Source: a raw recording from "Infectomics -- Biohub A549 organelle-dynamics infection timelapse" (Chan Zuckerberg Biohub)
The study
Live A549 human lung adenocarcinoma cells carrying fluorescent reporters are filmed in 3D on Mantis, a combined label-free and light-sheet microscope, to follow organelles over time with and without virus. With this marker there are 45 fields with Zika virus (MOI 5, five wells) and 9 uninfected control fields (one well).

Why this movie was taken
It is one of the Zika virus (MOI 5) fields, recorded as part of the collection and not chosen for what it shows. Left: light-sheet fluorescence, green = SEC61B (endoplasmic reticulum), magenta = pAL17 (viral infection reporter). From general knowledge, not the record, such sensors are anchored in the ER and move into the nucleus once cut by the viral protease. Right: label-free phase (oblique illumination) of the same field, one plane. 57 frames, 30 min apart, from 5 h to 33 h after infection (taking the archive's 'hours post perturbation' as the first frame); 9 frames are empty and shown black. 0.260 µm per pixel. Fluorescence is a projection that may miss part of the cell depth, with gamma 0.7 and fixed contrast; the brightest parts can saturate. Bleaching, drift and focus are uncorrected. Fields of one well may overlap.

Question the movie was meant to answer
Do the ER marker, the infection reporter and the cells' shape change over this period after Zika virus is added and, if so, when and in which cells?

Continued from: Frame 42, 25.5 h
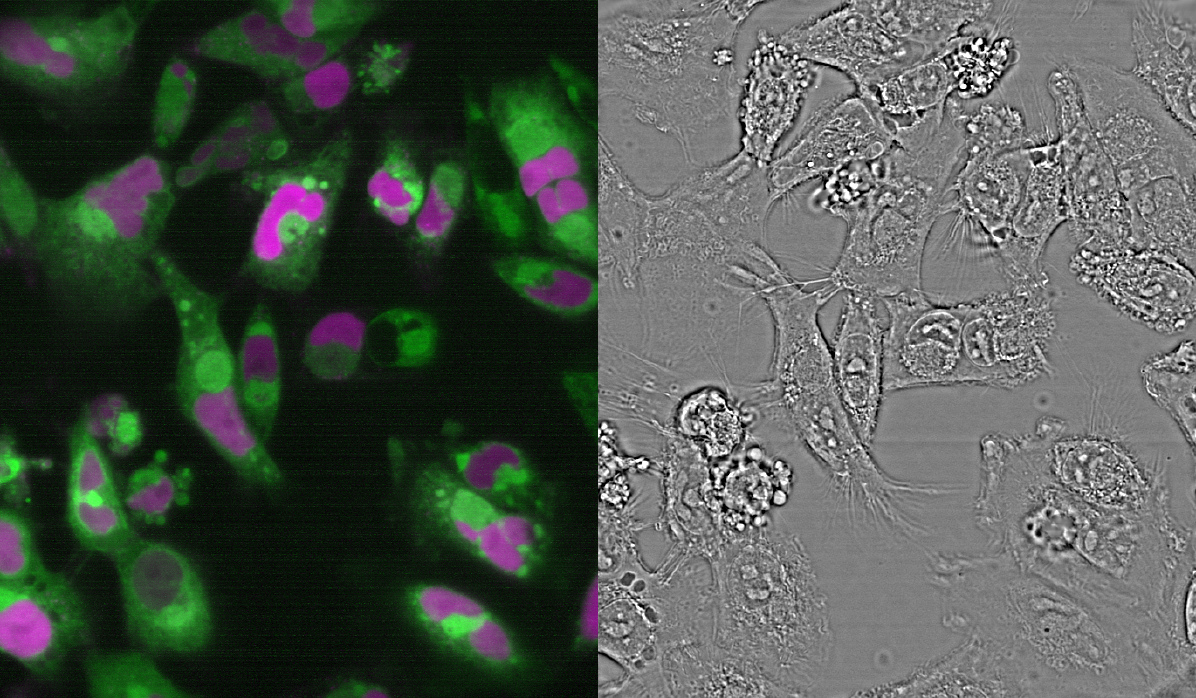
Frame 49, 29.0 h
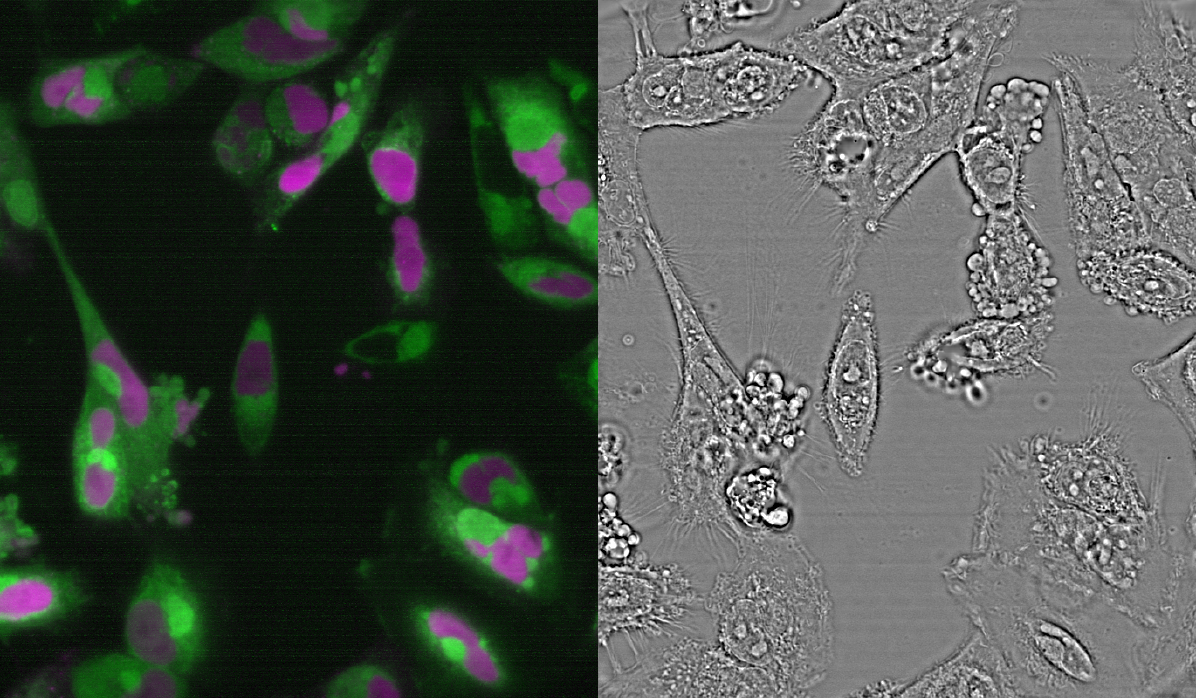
Death continues along different time courses, while ER compaction now runs in both directions. The lower cell with the spherical SEC61B mass is still spread at 28.5 h; by 29.0 h it has left its place, and an ER-bearing bleb cluster with a pAL17 fragment lies nearby, probably its remains. The cell beside the SEC61B-only daughter declines more slowly: its nucleus shrinks by 28.0–28.5 h, then only small pAL17 fragments and beads remain, which favours apoptosis. A left-edge cell also becomes beaded.

The spindle cell, which was the first beside the open space to form SEC61B globules, loses its ring-like ER mass to an even spread by about 26.5 h, and its nuclear pAL17 falls by about a quarter, perhaps because it makes less of both proteins. A lower-left cell that had looked SEC61B-only does the opposite: pAL17, near background at 21.5 h, rises in its nucleus as SEC61B condenses beside it from about 27 h, so it may be a late infection.

Force reshapes the survivors. The bright left-hand migrating cell stretches thin around its nucleus. The two bright right-hand cells contract end to end and bleb from 26.0 h, yet retain nuclear pAL17. The large left-hand cell migrates and draws out a tail. No division is visible.

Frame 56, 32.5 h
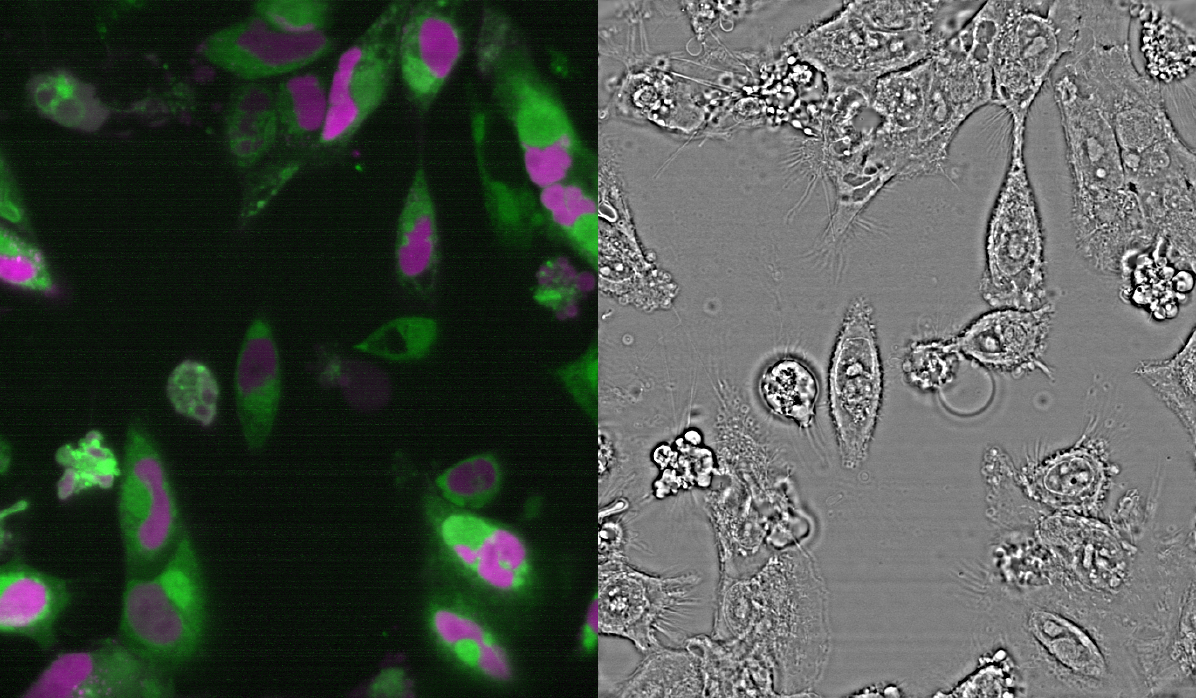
Death spreads, and some corpses now swell, suggesting that apoptosis-like fragmentation gives way to secondary lysis. Of the elongated left-hand cells, the one with SEC61B between two nuclear profiles is attached at 31.5 h but a bleb cluster by 32.0 h, keeping SEC61B with only weak pAL17 fragments. The right-edge cell with a pAL17 nucleus likewise collapses by 31.5 h. The large upper-left cell pulls back at 29.5 h and a swollen, diffusely labelled body remains, while the uppermost blebbing cell finally loses its labelled ER at 30.5 h and breaks into beads by 31.0 h, about 12 h after blebbing began. Beside the SEC61B-only survivor, a remnant inflates a thin-walled bubble by 32.0 h. It holds faint pAL17 but little SEC61B, as expected if freed reporter disperses while SEC61B stays in membrane.

Blebbing still does not fix the outcome: the two bright right-hand cells smooth and respread, joined by a thin process, with nuclear pAL17 retained. The bright migrating cell's apparently separate nuclear piece at 29.0 h was probably a lobe, because a narrow waist joins it from 29.5 h. The spindle cell keeps evenly spread ER and a dim nucleus; since it had responded early and strongly, a dim nucleus at this stage does not mean a cell escaped infection.

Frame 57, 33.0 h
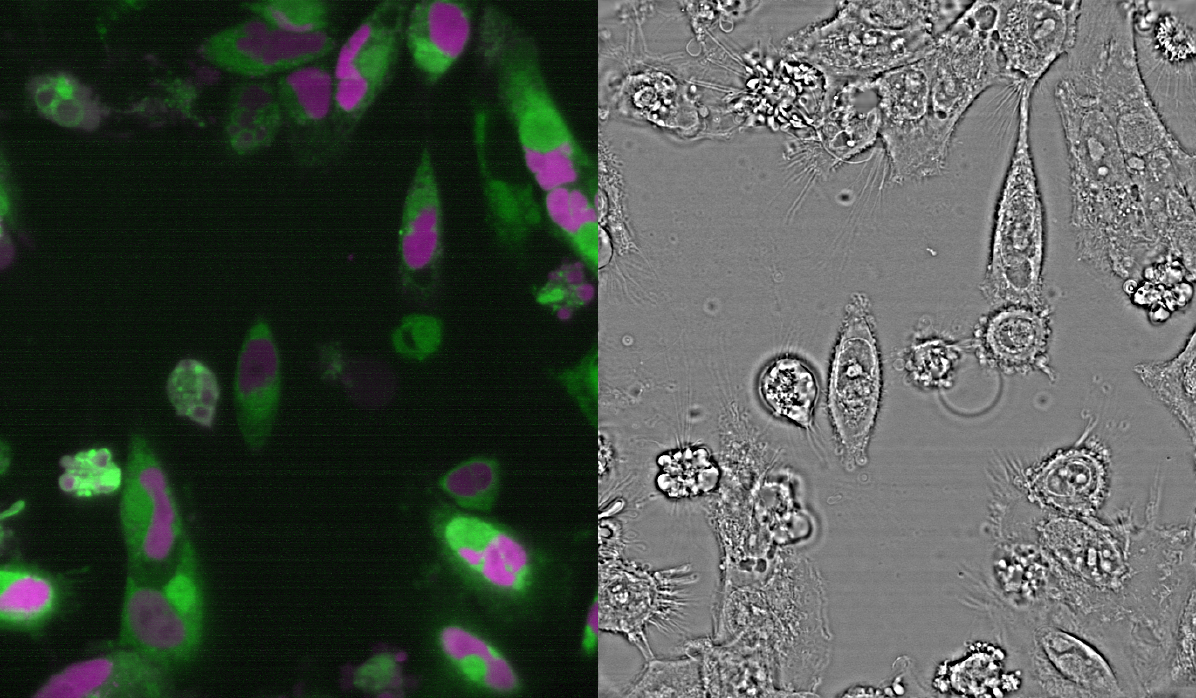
The infected-looking population keeps losing cells while survivors go on reshaping. The left-edge cell, attached with a bright pAL17 nucleus at 32.5 h, pulls back almost out of view by 33.0 h, leaving SEC61B-bearing material and a diffuse pAL17 body. That fits sudden collapse with reporter escape, but most of the cell is now hidden. The bubble beside the SEC61B-only survivor persists as its faint pAL17 dims slightly, consistent with slow leakage.

That survivor contracts from spindle to sphere, SEC61B ringing its dark interior. A nucleus-like outline in phase favours contraction over established mitosis, and earlier recoveries leave its fate open. An upper cell withdraws its globule-strewn process and spreads a thin ER sheet, while its neighbour shows several SEC61B-rimmed cavities, probably vacuoles.

By the end, bright and dim pAL17 nuclei coexist in living cells. Labelled cells cover about a quarter of the field, roughly half of what they covered at 5 h, whereas three uninfected fields fill to about three-quarters or more, with spread ER, dim nuclei and only isolated dead cells. That ties the changes here to adding Zika, although all the controls come from one well.

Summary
Zika replicates on ER membrane. The infection reporter pAL17 presumably sits there until viral protease frees it to enter the nucleus, while SEC61B follows the ER itself. From 5 to 9.5 h the A549 cells mainly divided and migrated, with largely dispersed ER and a baseline nuclear pAL17 pool that mitosis could mix and reset. One cell's nuclear pAL17 began rising at about 7–9.5 h; from 10.5–12 h it rose in many non-dividing cells as their cytoplasm dimmed, and SEC61B gathered into globules and dense juxtanuclear masses. Dense SEC61B patches grew from about 1% of the labelled area at 8.5 h to about 4% by 13.5–19 h. Between 12 and 20 h many nuclei became notched, crescent-shaped or lobed around those masses. Some affected cells still divided, the last at 16.0 h, and others blebbed and recovered. The first convincing death came at 21.0–22.0 h. Several cells collapsed at 24.5–25.5 h, and losses continued to 33 h, when labelled cells covered about half their starting area. Fragmentation resembled apoptosis, with swelling in some remains that suggests secondary lysis. Survivors kept migrating and reshaping.

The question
Yes, all three readouts changed, in most cells but not together. Nuclear pAL17 rose from about 7–9.5 h in the central cell and 10.5–13.5 h in others, nearly doubling in the upper-right cell; comparing 5.0 and 9.5 h with 16.0 h shows the difference. ER compaction began around 10–12 h and, with nuclear deformation, is plain at 16.0 and 23.0 h. Rounding before about 16 h was often mitosis; lasting collapse began at 21.0 h and is widespread at 33.0 h. One lower-left cell that looked SEC61B-only responded late, its nuclear pAL17 rising from 22 h and its ER condensing from about 27 h. The spindle cell responded first, then lost its ER mass and most of its nuclear pAL17, so a dim nucleus late on does not mean a cell was spared. Three uninfected fields, all from one well, showed dimming nuclei, dispersed ER, continued division and only isolated deaths. That makes reporter drift, SEC61B overexpression and imaging stress unlikely explanations. Lobed nuclei also occur in controls, so lobing counts only beside dense ER.

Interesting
1. Dense ER appears to deform nuclei, and the deformation returned within an hour of the central cell's division (14.5–15.0 h). Remodelled ER may be inherited or rapidly regathered. The association is clear; ER as the cause is only moderately likely. How the ER gathers is disputed: microtubules were dispensable in HeLa cells (PMC10754076) but needed in A549 (PMC13288479). Imaging nocodazole-treated and untreated infected cells, with NS3, double-stranded RNA and lamin staining, would test both.

2. Reporter brightness and blebbing did not predict death, but kinship might. The brightest cells migrated and two blebbing cells respread by 32.5 h, while another blebbed for about 12 h before breaking up. The central cell's two daughters moved apart yet died within an hour of each other, ten hours after birth. Shared viral load or stress could set a common clock; with one pair, confidence is low. Timing death in many sister pairs against unrelated neighbours, with caspase dyes, would test it.

3. I saw no clear division after 16.0 h, despite many earlier, while uninfected fields kept dividing to about 31 h or later under the same imaging and at higher density. Crowding and phototoxicity are therefore unlikely, and infection probably blocks cell-cycle entry or progression. Confidence is moderate from one infected field; cell-cycle reporters and division counts across all wells would test it.

